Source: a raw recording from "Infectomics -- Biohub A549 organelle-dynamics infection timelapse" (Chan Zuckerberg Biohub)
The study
Live A549 human lung adenocarcinoma cells carrying fluorescent reporters are filmed over time on Mantis, a combined label-free and light-sheet microscope, to follow organelles with and without flavivirus infection. With this marker the archive has 30 fields given Zika virus (five wells) and 6 uninfected fields (one well).

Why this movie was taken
It is one of the Zika fields, well B3, MOI 5, from a systematic collection; it was not chosen for what it shows. Left panel: fluorescence, green = TOMM20 (mitochondria), magenta = pAL17 (viral infection reporter). From general knowledge, not the record, sensors of this kind are anchored in the endoplasmic reticulum and move into the nucleus once the viral protease cuts them. Right panel: label-free phase of the same field, one plane. 61 frames, 30 min apart, from 5 h to 35 h after infection (taking the archive's 'hours post perturbation' as the first frame); 0.227 µm per pixel. Fluorescence is a projection that may miss part of the cells' depth, shown with gamma 0.7 and fixed contrast; the brightest parts can saturate. Bleaching, drift and focus are not corrected. Fields of one well may overlap.

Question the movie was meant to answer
Do the mitochondria, the reporter's location and brightness, and cell shape change over this period, and if so when and in which cells?

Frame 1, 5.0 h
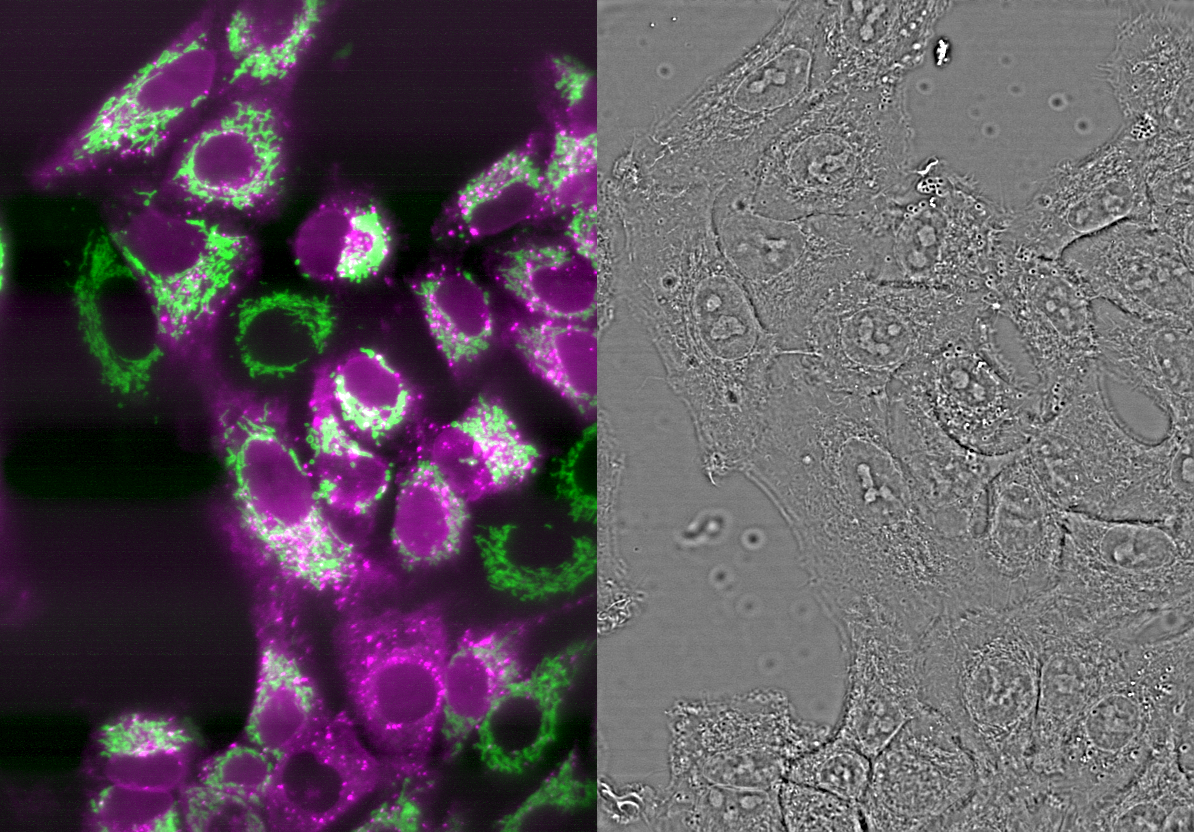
These A549 lung epithelial cells carry TOMM20, an outer-membrane import receptor that outlines mitochondria, and pAL17, a viral infection reporter. Mitochondria normally form a dynamic network that fuses, divides and spreads along microtubules. Zika virus enters by endocytosis, translates its RNA into one polyprotein at the ER, and cuts it partly with its NS2B-NS3 protease. If pAL17 is the usual ER-anchored type, that protease would free it to enter the nucleus. The experiment asks whether infection shifts the reporter, remodels mitochondria and finally changes cell shape.

At 5 h most cells still look healthy: they are spread in contact with neighbours, with clear nuclei and nucleoli in phase, and filamentous mitochondria surround the nucleus. pAL17 varies widely. Several cells have almost none, so they cannot report infection, while many already show diffuse nuclear signal plus cytoplasmic puncta; one near the bottom has puncta around a darker nucleus. Because viral protein is usually scarce this early, the nuclear signal may be baseline leakage or projected overlap rather than cleavage, so later change within each cell matters more than location now. A few cells already hold dense, clumped mitochondria, one neighbour has small ring-shaped ones, and one cell is granular in phase. This is probably pre-existing stress, though early infection is not excluded.

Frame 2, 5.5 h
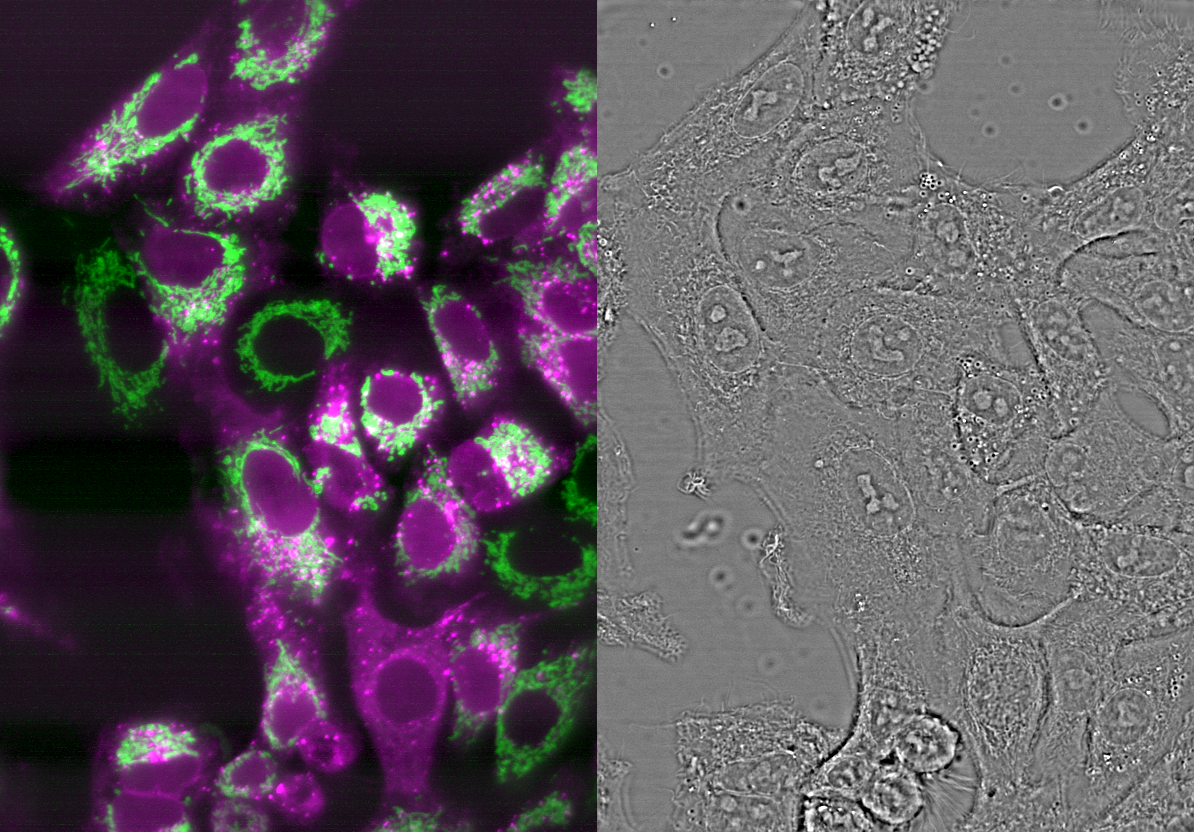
One cell near the bottom has very probably divided. The pAL17-punctate cell with the darker nucleus has been replaced by two small, rounded cells side by side, both carrying puncta, with fine retraction fibres still tethering them in phase. Its dark nucleus may therefore have reflected preparation for mitosis rather than reporter state. It also shows that at least this cell was still cycling.

Beside this pair, the strongly pAL17-positive cell has narrowed into a tailed shape, and its reporter looks more diffuse and less punctate, probably from ordinary retraction and migration. In the cells with clumped mitochondria, the dense masses have loosened into separate short tubules and rings, so the clumping is at least partly reversible, although depth and saturation may exaggerate this. The vacuolated, granular cell persists.

Most other cells keep filamentous networks, and nuclear pAL17 shows no consistent rise. Nothing here yet indicates spreading viral protease activity.

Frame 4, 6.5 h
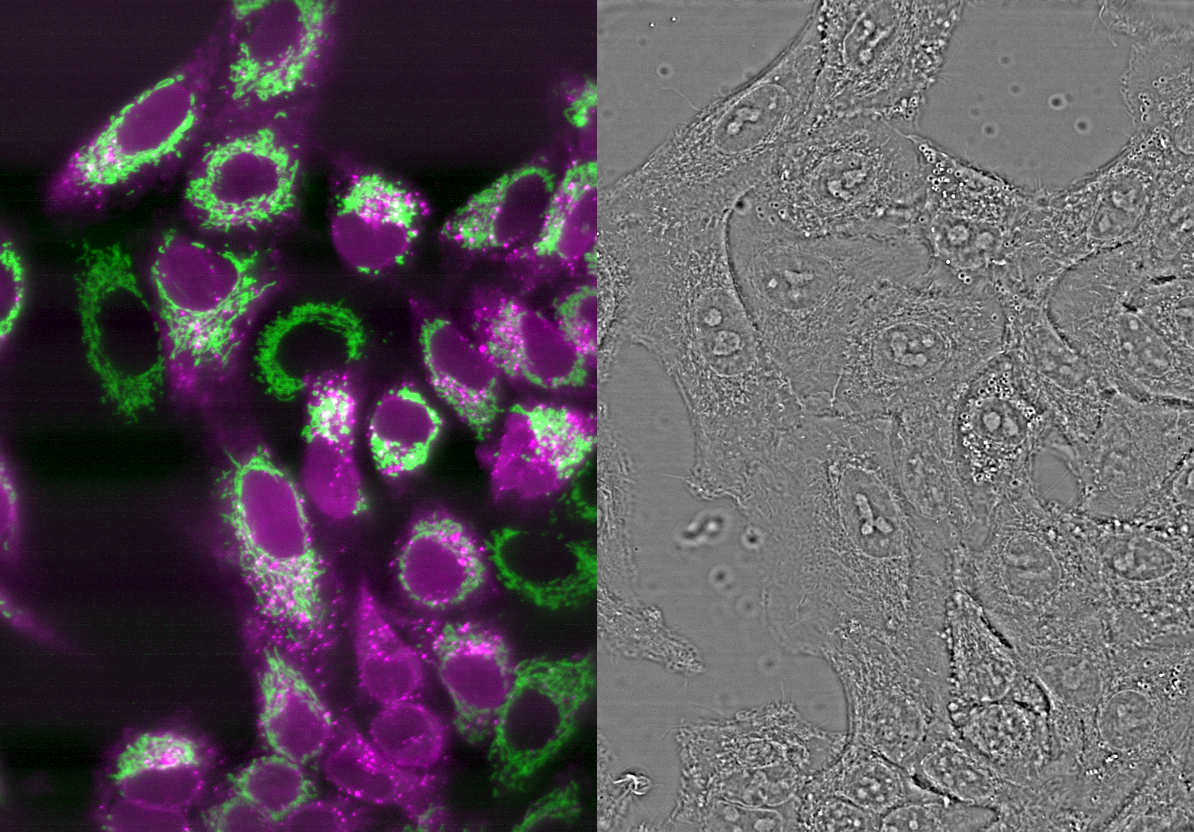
At least one pAL17-positive cell near the bottom is completing mitosis, and cycling continues in this group. By 6.0 h the strongly labelled, tailed cell was gone and two rounded cells occupied its place, one with pAL17 surrounding a dark centre, probably chromosomes excluding the reporter. By 6.5 h both have re-spread, and pAL17 again fills what look like reformed nuclei. The tailed shape I attributed to migration was therefore more likely pre-mitotic retraction, although the pair could instead be the earlier daughters, displaced. Nuclear pAL17 straight after division need not mean protease cleavage.

In the vacuolated cell, TOMM20-marked mitochondria are packed into thick perinuclear masses as vesicles or droplets crowd its cytoplasm, so the earlier loosening of clumps does not hold here. In a neighbouring cell, separate clumps have gathered on one side of the nucleus. This fits pre-existing stress, with early infection not excluded. Elsewhere networks stay filamentous, with no general rise in nuclear pAL17.

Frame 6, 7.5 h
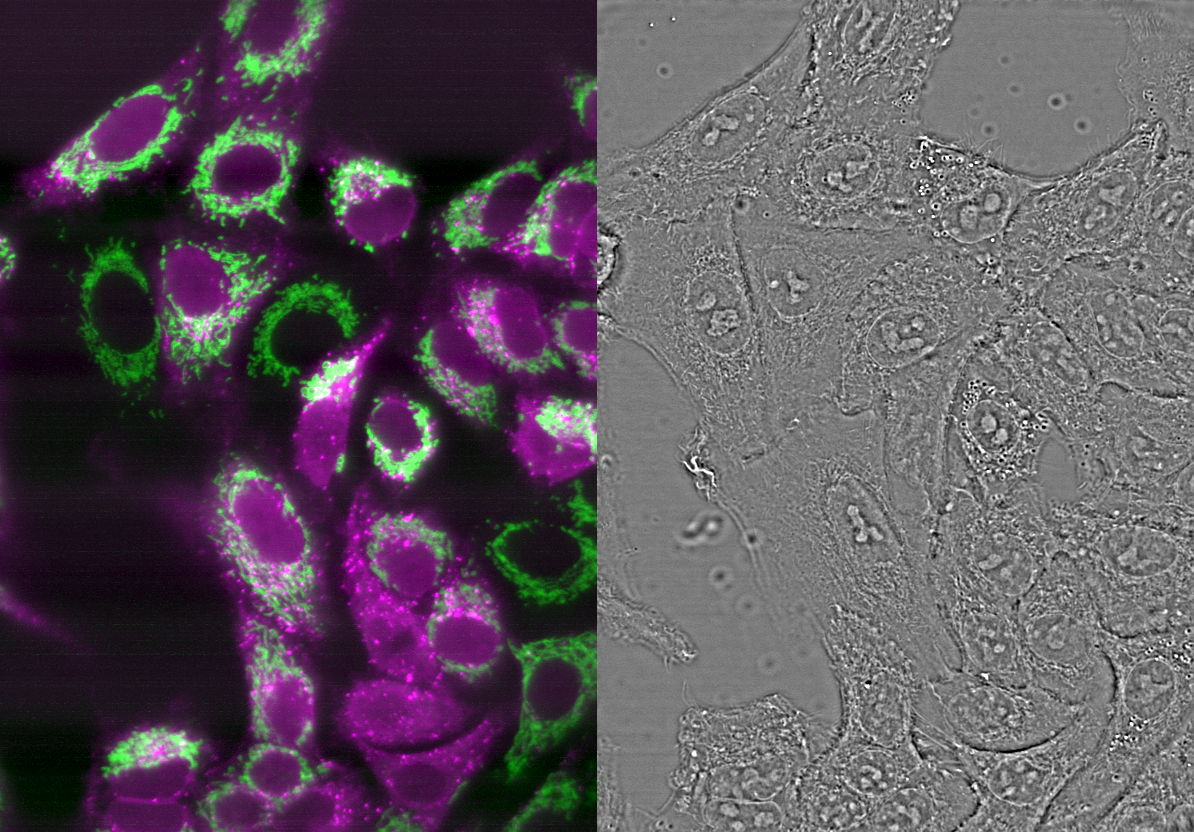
The post-mitotic pAL17-positive cells near the bottom are rebuilding their interphase shape. Compact and granular at 6.5 h, they have largely flattened by 7.0 h, and by 7.5 h they press broadly against their neighbours, with nucleoli visible in phase. Renewed adhesion and actin-driven spreading probably explain this better than a viral effect. Diffuse pAL17 and puncta persist in them, but they show almost no TOMM20 signal, so they cannot report mitochondrial change.

The clumped-mitochondria cell beside the vacuolated one stretches into a tapered form between 7.0 and 7.5 h. Its rounded and ring-like mitochondria are drawn into a dense cap at one nuclear pole, while pAL17 puncta extend into the new process. This suggests cytoskeletal repositioning of an already abnormal network. The vacuolated cell rounds up at 7.0 h, then partly re-spreads with its vesicles intact, so it is stressed but alive.

Most other networks remain filamentous, and nuclear pAL17 shows no consistent rise, so protease activity is still not evident.

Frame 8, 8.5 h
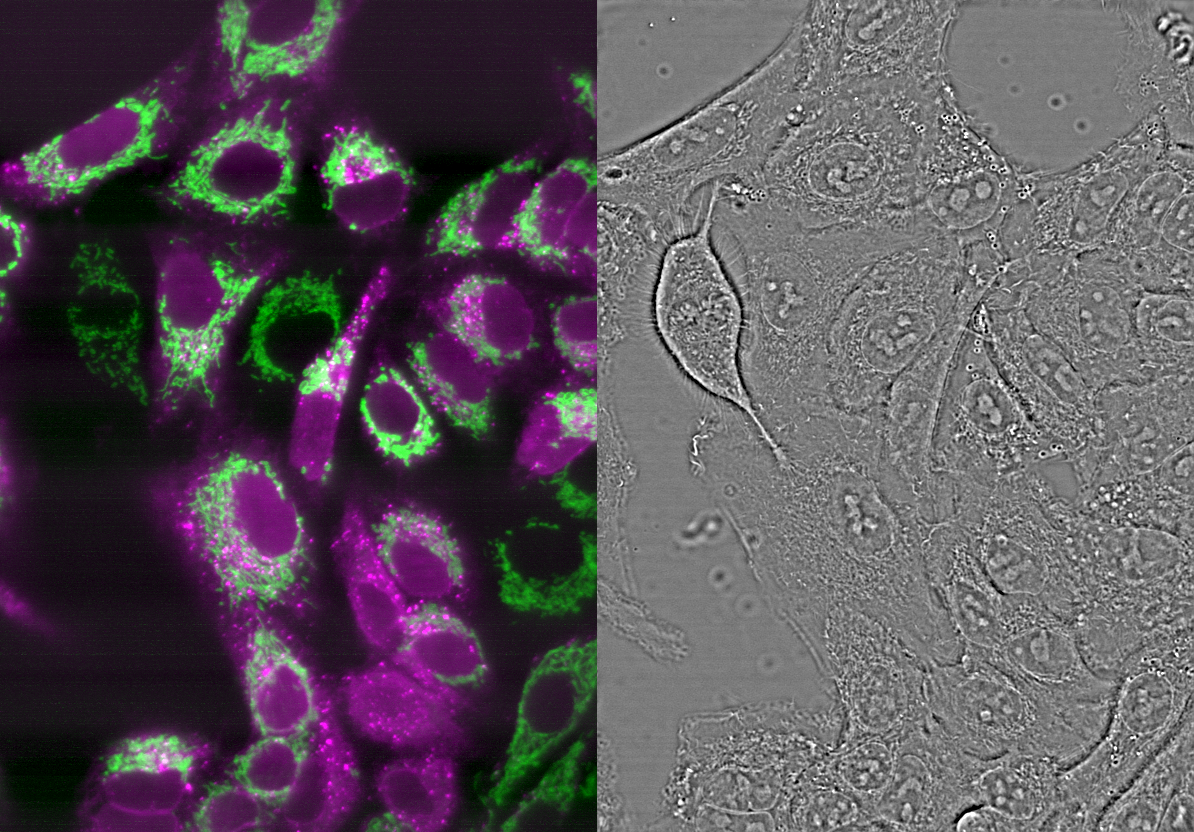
A cell without detectable pAL17, at the sheet's free edge, has probably entered mitosis. It was flat with visible nucleoli at 8.0 h. Within 30 min it has contracted into a thick spindle held by fine retraction fibres, and phase no longer shows a clear nucleus. Its TOMM20 network has dispersed into short, dimmer pieces that encroach on the former nuclear space. In other dividing cells, Drp1-driven fission and nuclear breakdown produce this pattern, but stress retraction remains possible until daughters appear. Without reporter, the cell cannot reveal its infection state.

The tapered cell keeps lengthening its process. Ring-shaped mitochondria spread from the dense cap into its base, with pAL17 puncta extending further, so the clump is still mobile, probably through microtubule transport. The vacuolated neighbour has flattened and its vesicles look fewer and more peripheral, suggesting partial recovery, although its mitochondria remain thick around the nucleus.

Elsewhere networks stay largely filamentous and nuclear pAL17 does not rise consistently.

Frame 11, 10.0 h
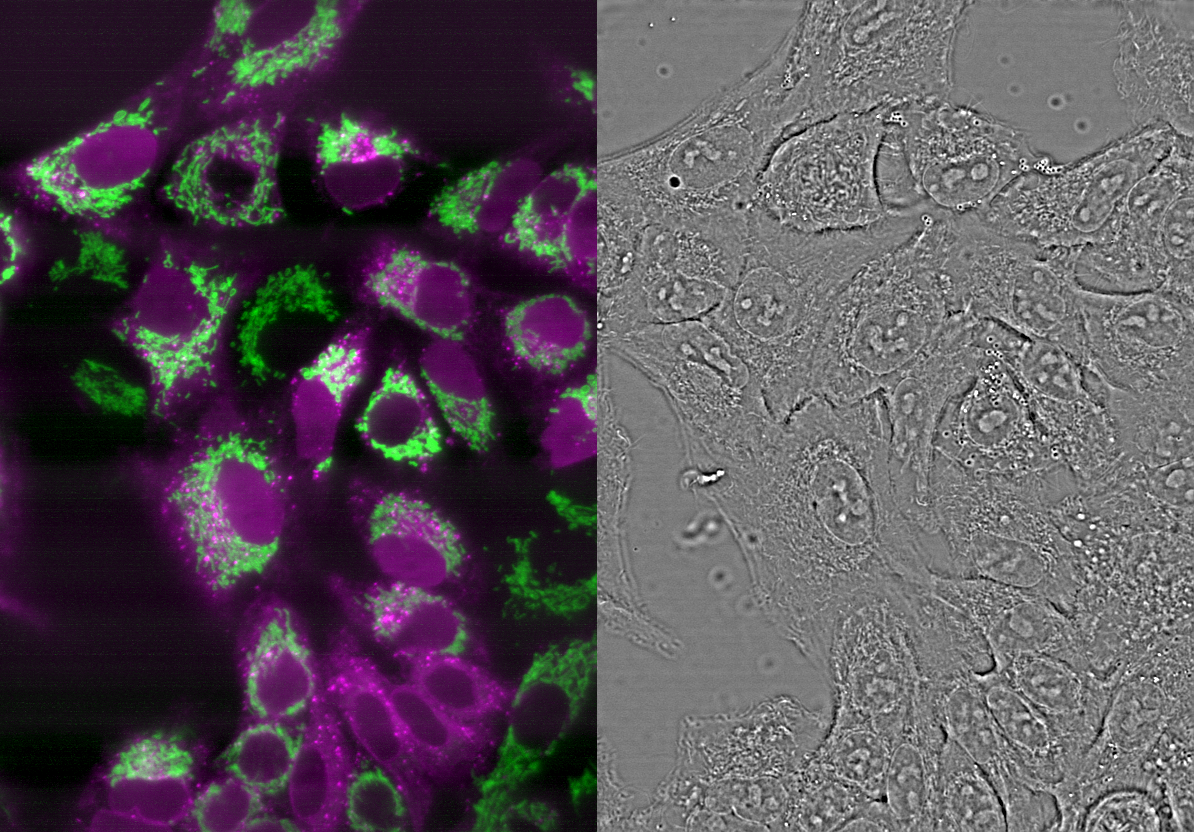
The reporter-negative edge cell did divide, confirming the earlier suspicion. By 9.0 h two smaller daughters lie where the single spindle-shaped cell was, and by 10.0 h both have flattened, regained nucleoli and gathered their TOMM20-marked mitochondria into compact networks beside the nucleus. Each inherited mitochondria, and re-adhesion took about an hour.

Near the upper free edge, a pAL17-positive cell is probably entering mitosis. Its borders retract, phase loses the clear nucleus, and filamentous mitochondria and reporter encroach on a shrinking, irregular dark centre, as expected if the nuclear envelope is breaking down around condensing chromosomes.

The tapered cell has withdrawn its process, so its extension was transient, but ring-shaped mitochondria stay packed at one nuclear pole. Vesicles are again conspicuous in the vacuolated neighbour, whose mitochondria remain thick, so my suggestion of recovery at 8.5 h was premature.

In the crowded lower cells, pAL17 still marks cytoplasm and nuclear margins strongly. No general nuclear rise suggests protease activity yet.

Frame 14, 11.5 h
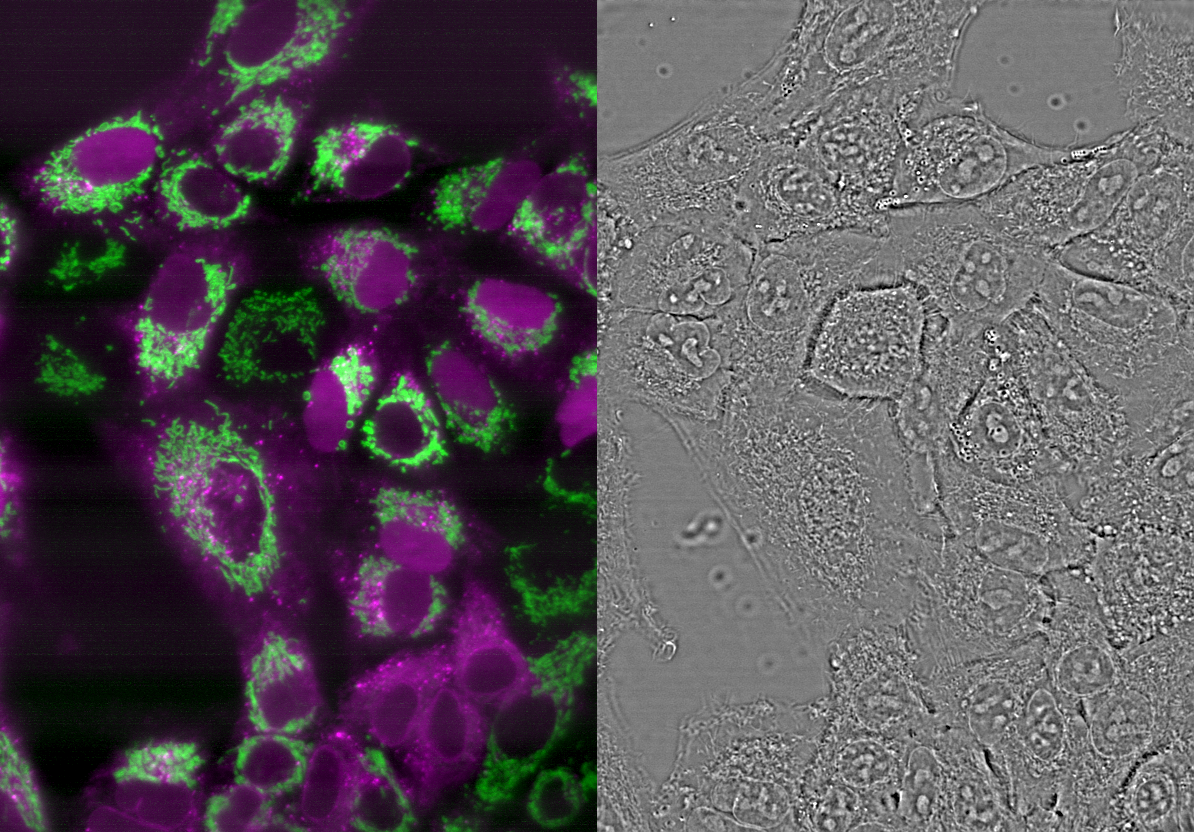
Reporter has begun to move into the nucleus in a subset of cells. In seven upper and central interphase cells the nuclear-to-cytoplasmic pAL17 ratio climbs together, from about 0.8-1.3 near 10.0 h to 1.3-1.9 by 11.5 h, as their cytoplasmic haze and puncta thin. A coordinated rise in separate cells is hard to explain by rotation or flattening and is not seen in uninfected fields of this experiment, so early viral protease cleavage is the likely cause. In other work a dengue protease reporter of this design began translocating 8-12 h after infection (PMC12336820). In the crowded lower group pAL17 stays stronger outside the nuclei.

The pAL17-positive cell near the upper free edge did divide, with two compact daughters by 10.5 h whose nuclei stay dim. Two more cells are probably entering mitosis. In the large cell beside the open gap, the nucleus holds strong pAL17 until 11.0 h; within 30 min that signal falls, mitochondria and puncta enter its space, and phase loses the nuclear outline. Envelope breakdown would let a soluble nuclear pool mix into the cytoplasm. A reporter-negative cell above it retracts into a thick-edged polygon as its perinuclear crescent scatters. Ring-shaped mitochondria and the vacuolated cell persist.

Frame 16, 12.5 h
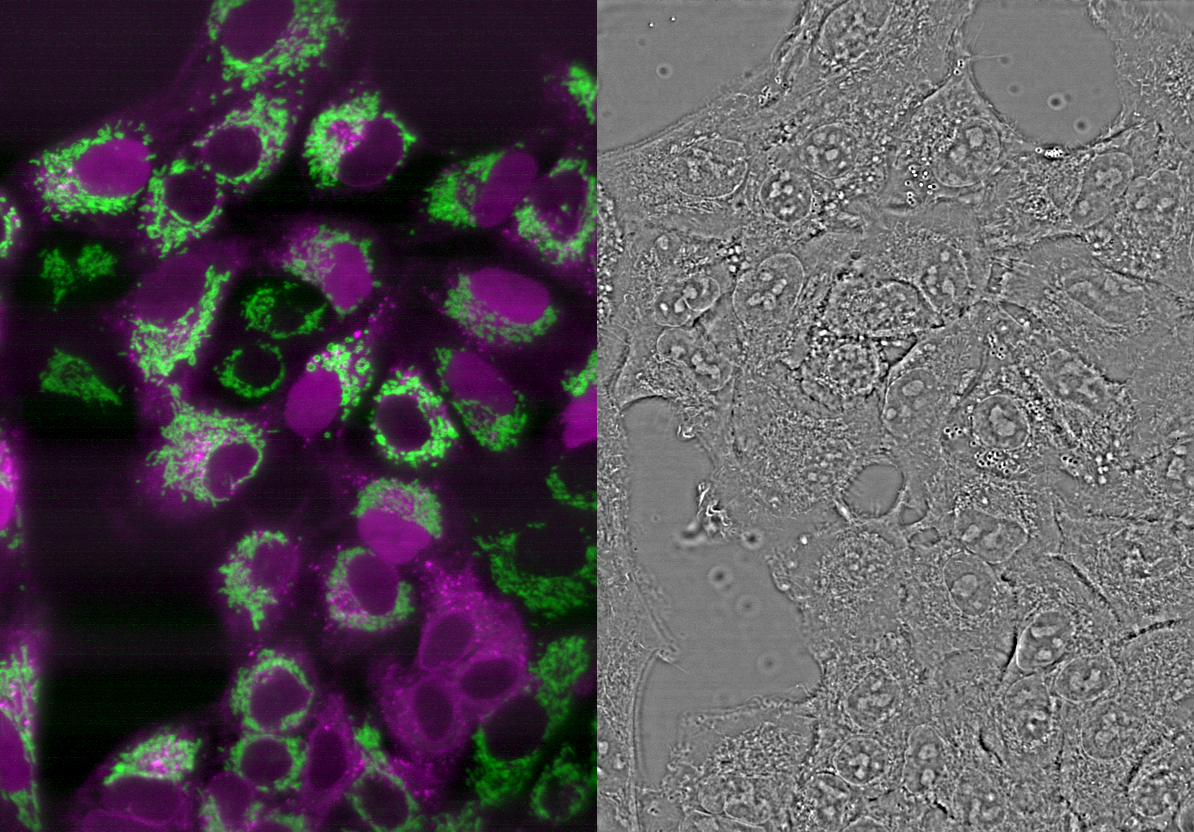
Both suspected mitoses have now produced daughters. The reporter-negative cell is in cytokinesis by 12.0 h: phase shows two rounded halves joined at a narrow waist, and TOMM20-marked mitochondria form a dumbbell through it. By 12.5 h each half has mitochondria curled around a reformed nucleus.

The large pAL17-positive cell divides with little rounding. At 12.0 h it is still drawn out and held by retraction fibres, with mitochondria and reporter excluded from a dark centre, probably its chromosomes. By 12.5 h two well-separated daughters have filamentous networks and dim nuclear pAL17, at about 0.6-0.9 of their cytoplasm and well below the parent's pre-mitotic level. Division therefore mixes the nuclear pool into the cytoplasm and re-import lags, so recent mitosis must be considered when reading this reporter. The gap opened by the two contracting cells has largely closed as they re-spread.

In the non-dividing subset, reporter keeps accumulating in the nucleus: the formerly tapered cell, whose mitochondrial rings disperse again, goes from a ratio of about 1.3 to 1.7 in this hour, and several neighbours reach 1.6-2.0. Progressive cleavage in these cells is likely, while the lower group's nuclei stay darker than their cytoplasm. The vacuolated cell persists, its nucleus still reporter-poor.

